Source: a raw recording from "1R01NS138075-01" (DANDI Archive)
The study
The depositors imaged calcium activity of anterior cingulate cortex neurons in mice over five days of mirror exposure, with behaviour recorded, to ask which circuit mechanisms underlie mirror-induced self-directed behaviour.

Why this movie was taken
It is one of many recordings in that collection: mouse05, a freely moving adult C57BL/6J, deposited session 1. The clip is an arbitrary excerpt starting about 12 min into a 45 min recording, and may be uneventful. Imaging used a head-mounted Inscopix one-photon miniature microscope (the file keyword "two-photon" conflicts with this). GCaMP6f brightens as calcium rises in active neurons. Left: fluorescence at fixed contrast. Right: the same field after light smoothing, with diffuse background and each pixel's median over the clip subtracted, so steady signal is removed and dark can mean below the median. Seven raw frames (about 20 per second) are averaged per frame, about 0.35 s apart, for 59.45 s; faster changes are blurred. Motion and bleaching are uncorrected, so shifts of the field can mimic signal changes. Scale is not recorded; the picture may be rotated or mirrored. Behaviour is not shown and times facing the mirror are not marked.

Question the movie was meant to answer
Which spots in the field change in brightness during this minute, when, for how long, and do any change together?

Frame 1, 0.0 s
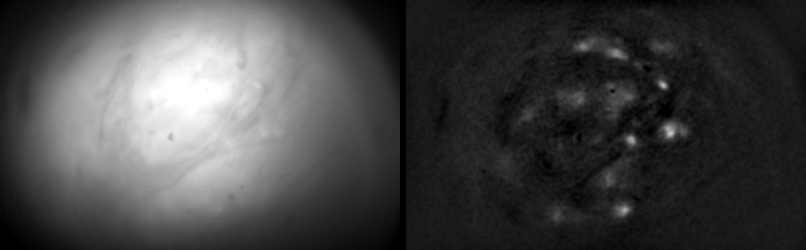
The anterior cingulate cortex of this mouse is partly active as the clip opens: about half a dozen compact spots, each plausibly one neuron's cell body or a small cluster, stand above their own median for the minute. Several flank the dark, branching blood vessels, which absorb light and cross the tissue obliquely. The brightest is a broad, uneven patch beside the vessels that could be two or more overlapping cells. Fainter, wider glows probably come from neuropil or out-of-focus cells, since one-photon light collects fluorescence from all depths.

In these neurons, spikes open voltage-gated calcium channels; calcium binds GCaMP6f, which brightens within tens to hundreds of milliseconds and, in other cortical recordings, fades over roughly a second or less after a brief burst. Longer glows therefore suggest repeated firing. Cingulate cortex integrates internal state, social and sensory signals, and the study asks how its ensembles relate to mirror-induced self-directed behaviour, though no behaviour is marked here.

One frame cannot show when these cells became active, or whether they share input. Dark spots at fixed specks and along vessel edges hint at slight field displacement, so the narrow signals beside vessels are the least certain. The coming frames will test which rise and decay independently.

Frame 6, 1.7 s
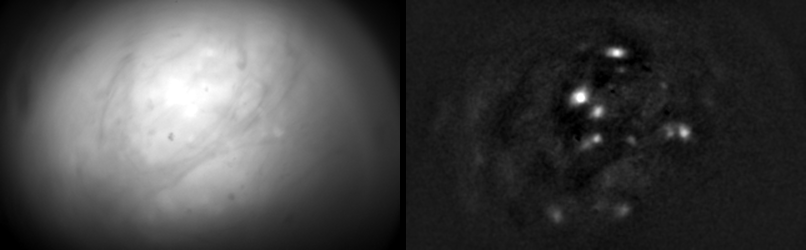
The active set of cingulate neurons turns over within two seconds, with cells switching on one after another rather than in one synchronous burst. A central neuron, only a diffuse glow at first, brightens until it clips from about 1.0 to 1.7 s, so its true peak is hidden, and the cell nearest the upper edge of the active group climbs to a peak near 1.4 s. Such rises outlast GCaMP6f's onset after a brief burst, so both probably keep firing as calcium accumulates. Two neighbours below the central cell join late, at about 1.4 and 1.7 s, while two small spots near the vessels fade.

The broad patch beside the vessels now resolves into at least two sources: one side dims as the other rises, peaks around 1.0–1.4 s and starts to fall. Opposite changes so close together are hard to explain by rigid field motion, although vessel-edge streaks do weaken as the field settles. The overlapping rises could reflect shared input, but one coincidence cannot show that.

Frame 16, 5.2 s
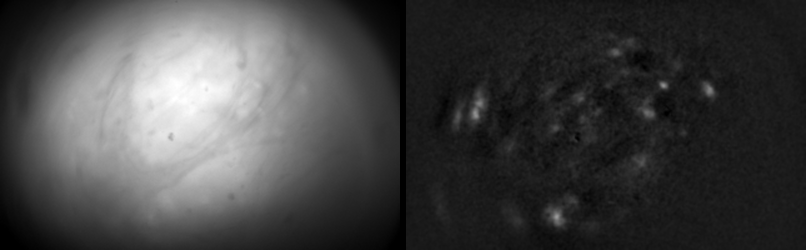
The cingulate ensemble that opened the clip falls silent cell by cell while other neurons take over. The central neuron fades over roughly 2.5 s. Its lower neighbours drop out sooner, and the cell at the upper edge is still faintly lit at 5.2 s. With one indicator throughout, these unequal decays suggest firing stops at different times, the slowest probably sustained by continued spikes, though differences in calcium clearance could contribute.

Beside the vessels, the patch active earlier declines as a compact neuron nearby brightens by 2.4 s, peaks near 2.8 s and is gone by 4.2 s. An adjacent source appears by 3.1 s, peaks near 3.8 s and outlasts it, so these look like two cells firing in succession. Of a pair at the lower edge, one dims while the other strengthens, and two more small cells light up at 5.2 s.

The parallel streaks at the far side, visible from about 3.5 s, run along a vessel but are not displacement, because the field is almost still then. Cells near the rim seen through an aberrated lens could look drawn out like this (GRIN lenses blur their periphery in other work [PMC12048154]), so calcium in out-of-focus cells is plausible; a change in blood flow is not excluded.

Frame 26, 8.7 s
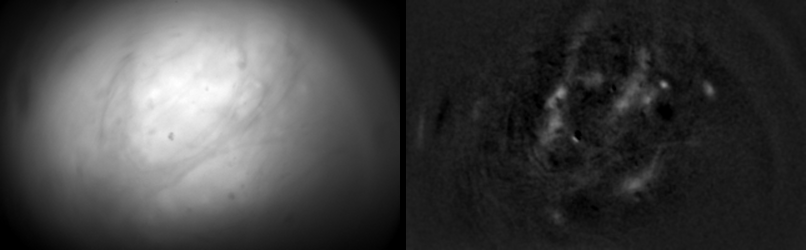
Two neighbouring cingulate neurons beside the vessels fire strongly together, but not in step: one is already rising at 5.2 s, the other only from 5.6 s, and both are bright by 5.9 s, enough to stand out in the unsubtracted fluorescence. The later starter drops steeply between 6.3 and 7.0 s, exposing a dimmer source just below it, while its partner stays bright until about 7.7 s and then fades. The near-shared onset could mean common input, but the unequal durations suggest that the partner keeps spiking longer. A third neuron, across the centre of the field, rises from 6.3 s, peaks at 7.0 s and is half gone by 7.7 s, so it overlaps the end of the pair's firing. In the lower-edge pair, the main cell dims while its partner briefly brightens at 6.6 s before fading too.

The broad glows at 8.7 s coincide with a small sideways shift of the field, which explains the fixed speck's bright-dark edge. The shift is far too small to create glows this strong in such smooth tissue. A change of focus or diffuse neuropil activity as the mouse moves could do so; in other recordings, many cingulate neurons change firing around locomotion [PMC8116624]. The outlying cell that dims by 7.7 s and returns at 8.0 s probably fired again.

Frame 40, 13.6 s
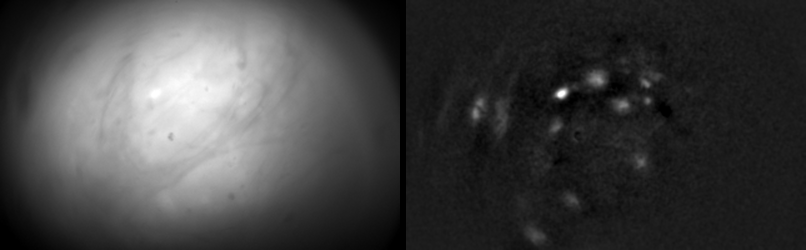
Several cingulate neurons become active close together, some of them for the second time. Beside the vessels, the compact neuron that began later in the 5.9 s pair fires again: it is bright enough at 10.5 s to show in the unsubtracted fluorescence, then fades from 11.9 s. Around its peak, four sources brighten between 10.5 and 11.2 s: two near it, one lower in the field and one across the centre. The last two soon decline, whereas the two near the compact neuron strengthen until about 12.2 s and are still lit at 13.6 s. The near-shared onset fits common input, while the unequal durations probably reflect cell-specific firing.

Another neuron across the centre fires twice: bright at 9.4 s, dim by 11.9 s, then clipped at 12.9 s in exactly the same place. A lower cell rises from below its median at 11.9 s to a clear glow at 13.6 s.

Three of the four group members had also glowed at 9.1 s, among the broad bands, and the shift then was too small to account for them. Part of that earlier event was therefore probably real activity, although a focus change remains possible. The streaks at the far side return at 13.6 s with the same shape as near 5 s while the field is still, so they are a fixed source switching on and off, probably out-of-focus cells.

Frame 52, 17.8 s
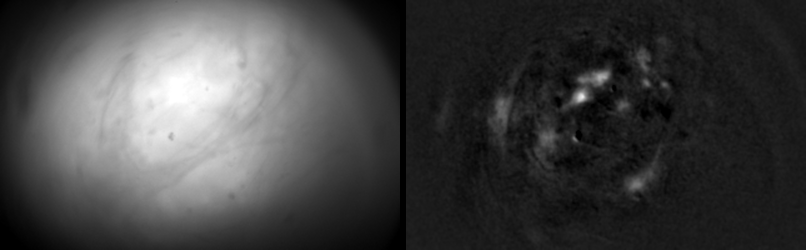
The group activation breaks up as its cingulate neurons fall silent at different rates, while three others fire again in a staggered sequence. The brightest neuron at 13.6 s fades steadily, taking about 1.5 s to lose half its signal, and its broader neighbour also declines. Such slow decays probably reflect continued but thinning spikes, since brief events in this field halve in about 0.7 s. One cell near the vessels and a lower cell dip at 14.3 s and recover by 15.0 s; another by the vessels dims until 15.0 s, then rebounds by 15.7 s. Their unequal timing argues against a simple shared pulse. A small neuron beside the fixed speck lights by 16.1 s, peaks at 16.4 s and is close to baseline by 17.5 s, resembling a short burst.

At 17.8 s several patches brighten at once, the central ones visible in unsubtracted fluorescence. One of them is the central neuron that dominated the opening seconds, back in the same place after about 10 s of silence; it rises over two frames, as firing would. The curved bands and the speck's bright-dark edge return, but the shift behind them is too small to light the patches. A focus change during movement could still affect the broader glows, so their share in the synchrony is less secure.

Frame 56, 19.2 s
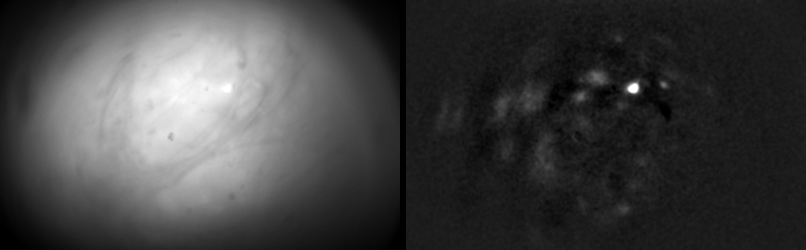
One cingulate neuron beside the vessels fires strongly and almost alone while most of its neighbours quieten. It is absent at 18.2 s, clear by 18.5 s, and by 18.9–19.2 s bright enough to stand out in the unsubtracted fluorescence. Calcium building over at least two successive frames suggests a burst of several spikes rather than one; the signal is clipped in the subtracted view, so its true peak is hidden. Field movement is an unlikely cause, because the cell brightens as the curved bands and the speck's bright-dark edge disappear. A smaller neuron across the adjacent vessel peaks slightly earlier, near 18.5 s, and is fading by 19.2 s, so the two overlap without matching.

The two central patches stay lit after the field settles, which supports real firing at 17.8 s, but both dim steadily. The lower patch has largely gone by 18.9 s, alongside the shift, so its share in that apparent group event remains doubtful.

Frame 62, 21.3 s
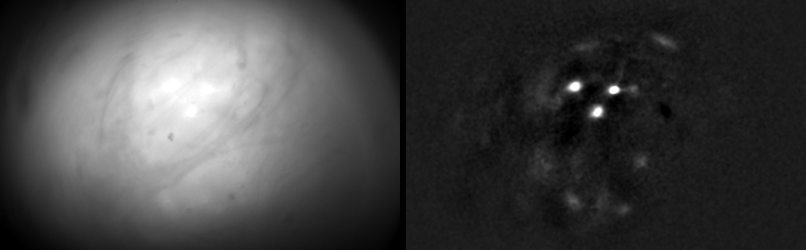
The cingulate activity passes from one strongly firing neuron to three neighbours that switch on one after another and end up active together. The neuron beside the vessels that dominated at 19.2 s fades over about 2 s. Meanwhile the central neuron appears at 19.9 s and climbs to 21.0 s; a second brightens from 20.6 s next to the fading central patches, and a third emerges beside the first neuron, strong by 21.0 s. All three show in the unsubtracted fluorescence, and their staggered climbs suggest repeated spikes. Shared input with cell-specific delays, or local recruitment, could explain the order, but neither is shown. The field is steady, so movement is unlikely.

A thin glow linking the third neuron to the fading one may be a calcium-filled neurite or simply overlapping blur. At the lower edge, one cell peaks near 19.9 s and fades as its neighbour lights at 20.6 s, again a handover. The broad glows across the centre weaken, so activity is now concentrated in fewer, stronger cells.

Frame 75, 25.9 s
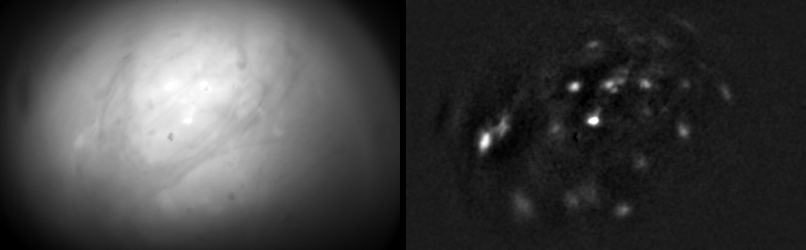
Cingulate activity spreads from three strongly firing neighbours to a larger, dispersed set, recruited in stages. Of the trio, the central one has begun to fade by 22.7 s, just as a new neuron flares right beside it: this one is strong at 23.1 s, clips at 23.4 s and has mostly gone by 24.8 s. Another of the trio declines by about 24.5 s, while the third holds bright for several seconds and weakens only by 25.9 s, probably through sustained spiking. Close to the fading central cell, a separate compact neuron turns on by 25.2 s and brightens further; its thin tail may be a neurite or residual glow from that cell.

At the far side of the field, a source appears at 22.0 s and strengthens to 25.9 s. Its branched companion could be dendrite, another cell or vessel edge. Across the vessels, two neurons are lit by 23.8 s, when a lower-edge cell peaks; a nearby spot that had faded since its glow at 21 s relights from 23.8 s, suggesting renewed firing. The 23.8 s overlap permits shared input, but durations differ. Curved outer streaks come and go while the field stays steady, so they are more likely cells blurred at the rim of the lens than movement.

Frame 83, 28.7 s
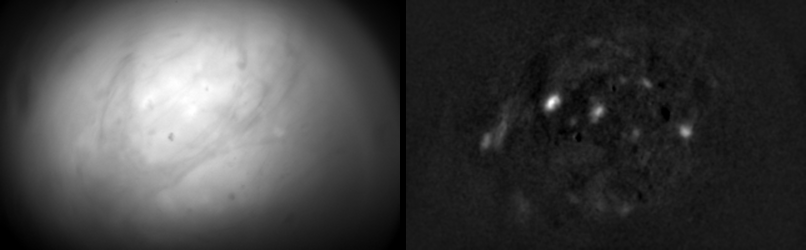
The dispersed cingulate ensemble thins out as its cells fall silent and a few neighbours take over, several of them firing again. The compact neuron with the thin tail dims by 26.9 s while a second source brightens where the tail was, overtakes it by 27.3 s and declines by 28.3 s. That second source sits exactly where the central cell of the earlier trio fired at 21 s, so it is the same neuron starting again, and the tail was probably its residual glow rather than a neurite. Across the vessels, a neuron already active near 24 s jumps back up between 26.2 and 26.9 s, showing in the unsubtracted fluorescence, then fades only partly. Another, barely visible at 27.6 s, is bright by 28.3 s and stronger at 28.7 s; it is the cell across the centre that last fired at 7.0 s.

The far-side source fades over more than 2 s, but its branched companion dims less, which weakens the idea that it is simply that cell's dendrite. The upper row and lower cells also quieten. Dark marks at the fixed specks from 26.9 s show a slight displacement, so the weakest fades are less secure.

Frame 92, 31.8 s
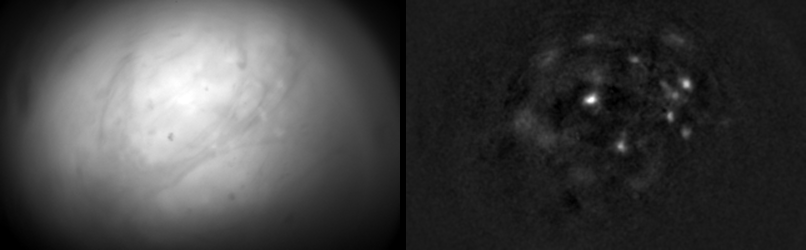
Cingulate activity passes to a new set of cells, one of which probably reveals its dendrite. The neuron beside the vessels that was brightest at 28.7 s fades to a third of its peak by 30.1 s, and the far-side pair is nearly gone by 30.8 s. The neuron across the vessels that rebounded at 26.9 s brightens a third time, peaks around 29.7–30.1 s, visible in the unsubtracted fluorescence, then decays.

Another neuron lights by 30.4 s together with a thin, angled process. The process is strongest at 30.8–31.1 s and fading at 31.5 s, when the cell body peaks. Spikes spreading back into a dendrite could produce this, because a thin process gains and clears calcium faster than a soma. A vessel edge is unlikely: the field shifts too little to create this contrast, although parallel streaks around it at 31.1 s do mark a brief jolt.

A broad glow in the lower field, seen before at 8.7 and 17.8 s, returns from 29.7 to 31.1 s with a similar shift. An equal shift at 27.6 s left that spot dark, so displacement alone does not produce it. In the centre, the active patch splits into two lobes at 30.8 s, and one then dominates, probably two adjacent cells. By 31.8 s several small sources cluster across the vessels, with unequal onsets.

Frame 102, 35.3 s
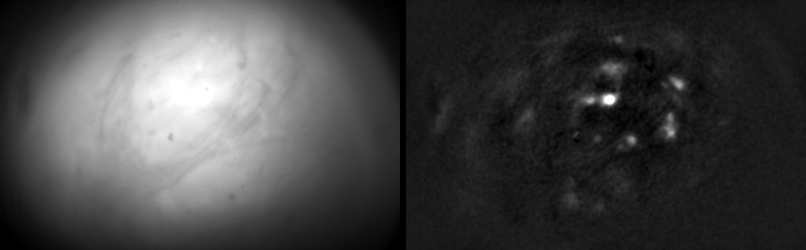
Cingulate activity is handed over between adjacent neurons at three sites, each on its own schedule. The dominant central neuron brightens until about 32.9 s, when its immediate neighbour first appears. Both are lit at 33.6 s; the first then declines while the second dips slightly at 34.3 s and surges to clipping by 35.3 s. Two separate spots with opposite trends indicate two cells rather than one displaced source, and the dip and surge suggest a second burst of spikes.

Across the vessels, two neurons flare together by 32.5 s, visible in the unsubtracted fluorescence. As they fade from 33.6 s, other sources emerge beside each. The shared onset may reflect common input; local excitation could also produce such successions, but neither is shown.

Below the central pair, one small cell lights at 34.3 s and is fading at 35.3 s as another strengthens. A broad glow above them from 34.3 s is probably out-of-focus cells or neuropil. Outer streaks and the speck's edge at 35.3 s suggest renewed movement, so the curved tail beside the fading central cell is uncertain.

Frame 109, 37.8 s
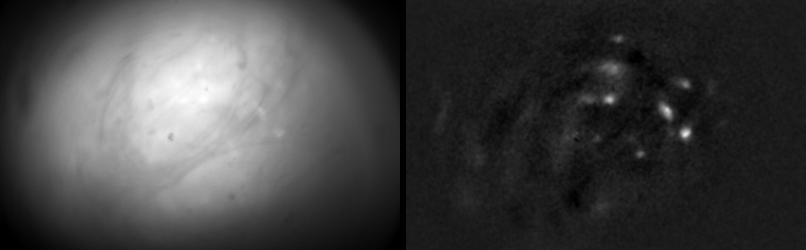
Cingulate activity drains from the central neuron toward cells across the vessels, and two small neurons fire briefly on the way. The central neuron, clipped until about 36.0 s, fades steadily to 37.8 s, slowly enough to suggest a tapering spike train. The small cell near the fixed speck, which was fading at 35.3 s, fires again: it climbs from a faint glow at 35.7 s to a higher peak at 36.4 s and is almost gone by 37.8 s. Another, below the fading lower cell, peaks at 37.4 s and is already weaker one frame later. Both resemble short bursts, and their separate timing argues against a shared pulse.

Across the vessels, the elongated source's lower part fades while its upper part strengthens, so it is probably two cells. The compact neuron beside them, last active near 30 s, returns at 37.1 s and shows in the unsubtracted fluorescence by 37.8 s. Farther up, a fading cell is followed by 37.1 s by a brighter spot slightly outward, probably a neighbour, since the central neuron has not shifted. Broad far-side streaks wax and wane while the field hardly moves, so out-of-focus cells, neuropil or blood flow are likelier sources than displacement.

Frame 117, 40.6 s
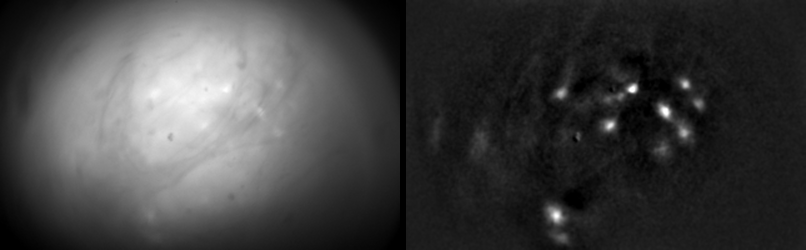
Cingulate neurons dip into a relative lull and are then recruited as a group across the field, the densest cluster of onsets so far. Until 38.8 s the central cells and the elongated source across the vessels weaken, while the compact neuron beside it peaks near 38.1 s and then declines slowly. The elongated source rebounds from 39.2 s and is clipped by 39.9 s, probably through renewed spiking. A lower-edge neuron climbs steadily from 38.5 s, joined later by a fainter source beside it.

Between 39.5 and 40.2 s, at least four separate spots appear: one below the central cells, one on their far side and two beyond the vessels. A small cell in the central row then surges by 40.6 s, as the broad patch above it fades; it is the neuron that fired almost alone at 19 s. The far-side spot and one of those beyond the vessels have also fired before, so this group mixes neurons that earlier were active at different times. Near-shared onset fits common input, though local excitation or coincidence among busy cells could give the same picture.

The speck's edge strengthens slightly, but the field hardly shifts while these cells switch on, so movement does not explain the shared timing. Several of the cells also show in the unsubtracted fluorescence.

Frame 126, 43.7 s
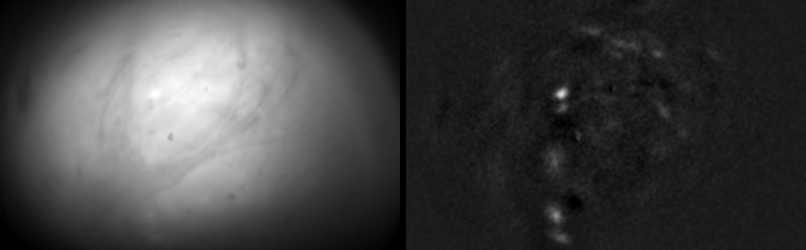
The group activation ends with most cingulate neurons falling silent in parallel, while one far-side neuron keeps firing strongly. The small central-row neuron peaks at 40.9 s and is near baseline by 43.0 s; the cell below it, the elongated source and its neighbours across the vessels decline over much the same 2–3 s. The central-row neuron loses half its signal in about 1 s, the same pace as after it fired alone at 19 s. The parallel fades may therefore show little more than calcium clearing after firing stops at similar times; waning common drive or recruited inhibition is possible but not needed.

The far-side neuron, the one that fired twice between 9 and 13 s, instead climbs to clipping by 41.3 s, stands out in the unsubtracted fluorescence, and weakens only from 43.0 s, so it probably sustains a spike train. A thin process above it has gone by 42.7 s while the soma stays clipped. That fits a dendrite clearing calcium faster. The largest jolt of the field comes later, at 43.0 s, and fills the view with fine edge streaks for one frame.

A second source emerges just below it at 43.7 s. A diffuse source farther down, clear by 42.7 s, persists, and at the lower edge the main neuron dims while its partner stays lit.

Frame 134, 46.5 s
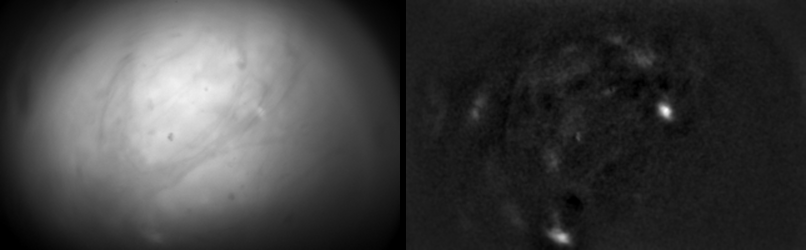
Cingulate activity leaves the far-side neurons and concentrates in two widely separated cells that start at different times. The second source just below the far-side neuron flashes briefly, nearly matching it at 44.1 s, then both drop by 44.8 s. The far-side neuron had already been declining since 43.0 s and its neighbour fired for only about a second, so they probably ended separate trains rather than losing one drive. The upper cell's remnant lingers past 45.5 s.

At the lower edge, the main neuron fades as its partner strengthens by 44.8 s and stays bright to 46.5 s, probably through sustained spiking. Across the vessels, a compact neuron is nearly dark at 45.1 s, visible at 45.5 s and still climbing at 46.5 s, when it stands out in the unsubtracted fluorescence. It lies where the upper part of the elongated source was active until about 43 s, so this is best explained by the same neuron falling silent and firing a fresh burst.

Two diffuse upper sources come and go around 44.8–45.5 s, probably neuropil or out-of-focus cells. The far-side streak at 46.2 s repeats the shape and place it had near 5 and 14 s while the field is steady, so it is a recurring source rather than movement.

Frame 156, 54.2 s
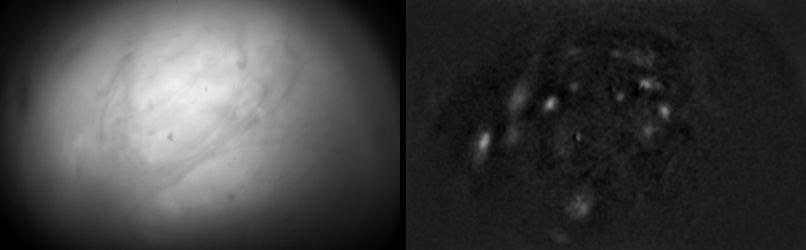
Cingulate activity falls to a few neurons, then is re-recruited in stages across the field. The compact neuron across the vessels holds bright through 47.9 s, has nearly faded by 50.4 s and is strong again at 51.8–52.8 s, so it probably fires another spike train. A curved source beside it lights with that rebound but keeps its own time course, suggesting shared recruitment of separate cells. In the upper row, one cell peaks at 47.2 s and has mostly faded before its close neighbour lights, to peak at 50.7 s, so they fire in turn with a gap rather than in a direct handover.

One central spot flashes at 51.8 s and is fading by 52.8 s, when two others flank its place; one of these peaks at 53.5 s and is already dimming at 54.2 s, as a far-side neuron rises. The lower-edge cell, lit for more than 10 s, finally fades as the spot above it climbs from below its median to a glow. That spot had stayed dark since about 37 s, in the unsubtracted fluorescence too, so a cell that glows on and off through much of the minute paused for roughly 15 s. The elongated far-side glow follows a vessel and remains ambiguous.

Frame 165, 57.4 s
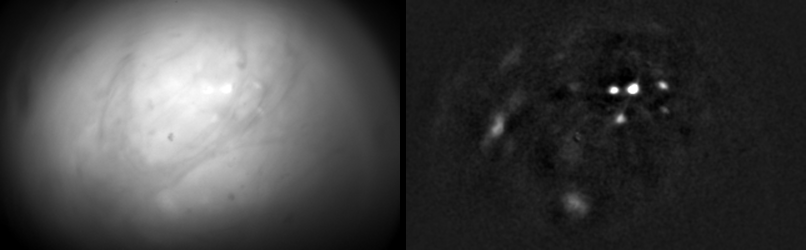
Two neighbouring central neurons fire in succession, among the strongest activity of the minute, as the earlier set fades. The first is a faint spot at 55.3 s, clips by 56.0 s and dims only by 57.4 s; the second appears faintly at 56.3 s and clips by 57.0 s. Both light up the unsubtracted fluorescence at separate places, so these are two cells, each probably firing a sustained spike train. They are the same two neurons that fired between 18.5 and 22 s, but then the second led and the first followed about 2.5 s later. The reversed order argues against a fixed chain from one cell to the other; independent firing or staggered shared input would fit as well. The darkness around them is likely from background subtraction, not evidence of inhibition.

By 57.4 s a third neuron below and a fourth across the vessels also light; the fourth is a member of the pair that fired at 5.9 s. A thin process running between the second and third is plausibly a calcium-filled dendrite, though which cell owns it is unclear.

Across the vessels, one cell peaks around 55.3–56.0 s and fades; its neighbour flashes briefly at 54.6 s. The diffuse lower source dips at 55.3 s and rebounds by 56.0 s, but may be out of focus. Far-side streaks remain ambiguous.

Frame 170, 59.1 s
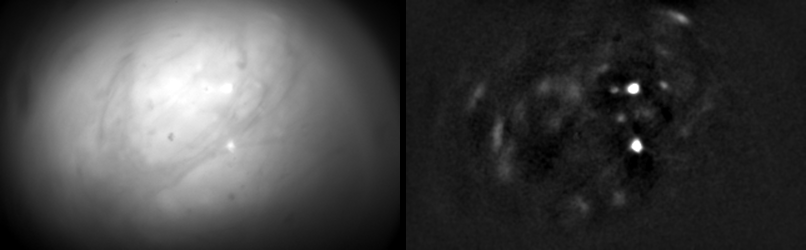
One more cingulate neuron joins the active set with a strong burst, while the second central neuron keeps firing. The newcomer, beside the vessels below the third cell, is absent at 57.7 s, faint at 58.1 s, bright by 58.4 s and clipped by 58.8 s. It stands out in the unsubtracted fluorescence, so repeated spikes are likely. Thin processes reach from it at 58.4–58.8 s and weaken by 59.1 s while the soma stays bright, as expected of dendrites that clear calcium faster.

The third cell peaks at 57.7 s and then fades. The process above it strengthens with that peak and is largely gone by 58.1 s, although the second neuron stays clipped, so it more likely belongs to the third cell. The first central neuron and the cell across the vessels also decline. Their staggered timing argues against one shared pulse, but cells firing independently would look the same, so a chain of recruitment is not shown.

The lower diffuse source weakens as its neighbour glows briefly. Broad glows and the outer upper-edge streak are less secure.

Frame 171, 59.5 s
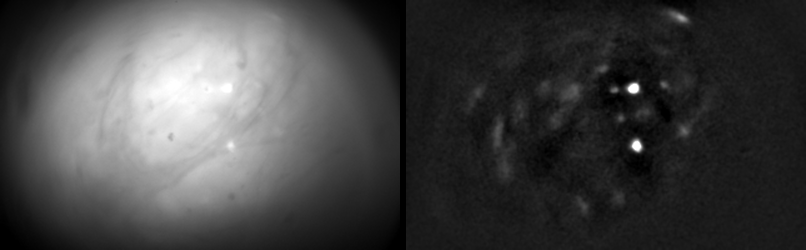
The clip ends with the same two cingulate neurons strongly active and little new recruitment. The second central neuron stays clipped, now for about 2.5 s, so it is probably still spiking. The newcomer beside the vessels also remains clipped, but its bright area shrinks slightly and the faint trace of its process is nearly gone. Its calcium may therefore be starting to fall, though clipping hides the true level.

The third cell keeps dimming, while the first central neuron and the small cell across the vessels hold at a low residual glow. Farther out beyond the vessels, a source that was barely visible at 59.1 s becomes a small glow. It lies where the neuron that fired most often in this minute had been active (near 1, 24, 27, 30 and 38 s), so a new burst there is plausible, though one frame cannot confirm it. The broad central glows remain uncertain.

Over the minute, most of the stronger sources fire more than once, in the same place but with different partners and order. Staggered activity is commoner than shared onsets, yet neither the handovers between neighbours nor the groups near 9, 11 and 40 s clearly exceed what so many independently busy cells would give. Without marked behaviour, none can be tied to mirror-directed actions.

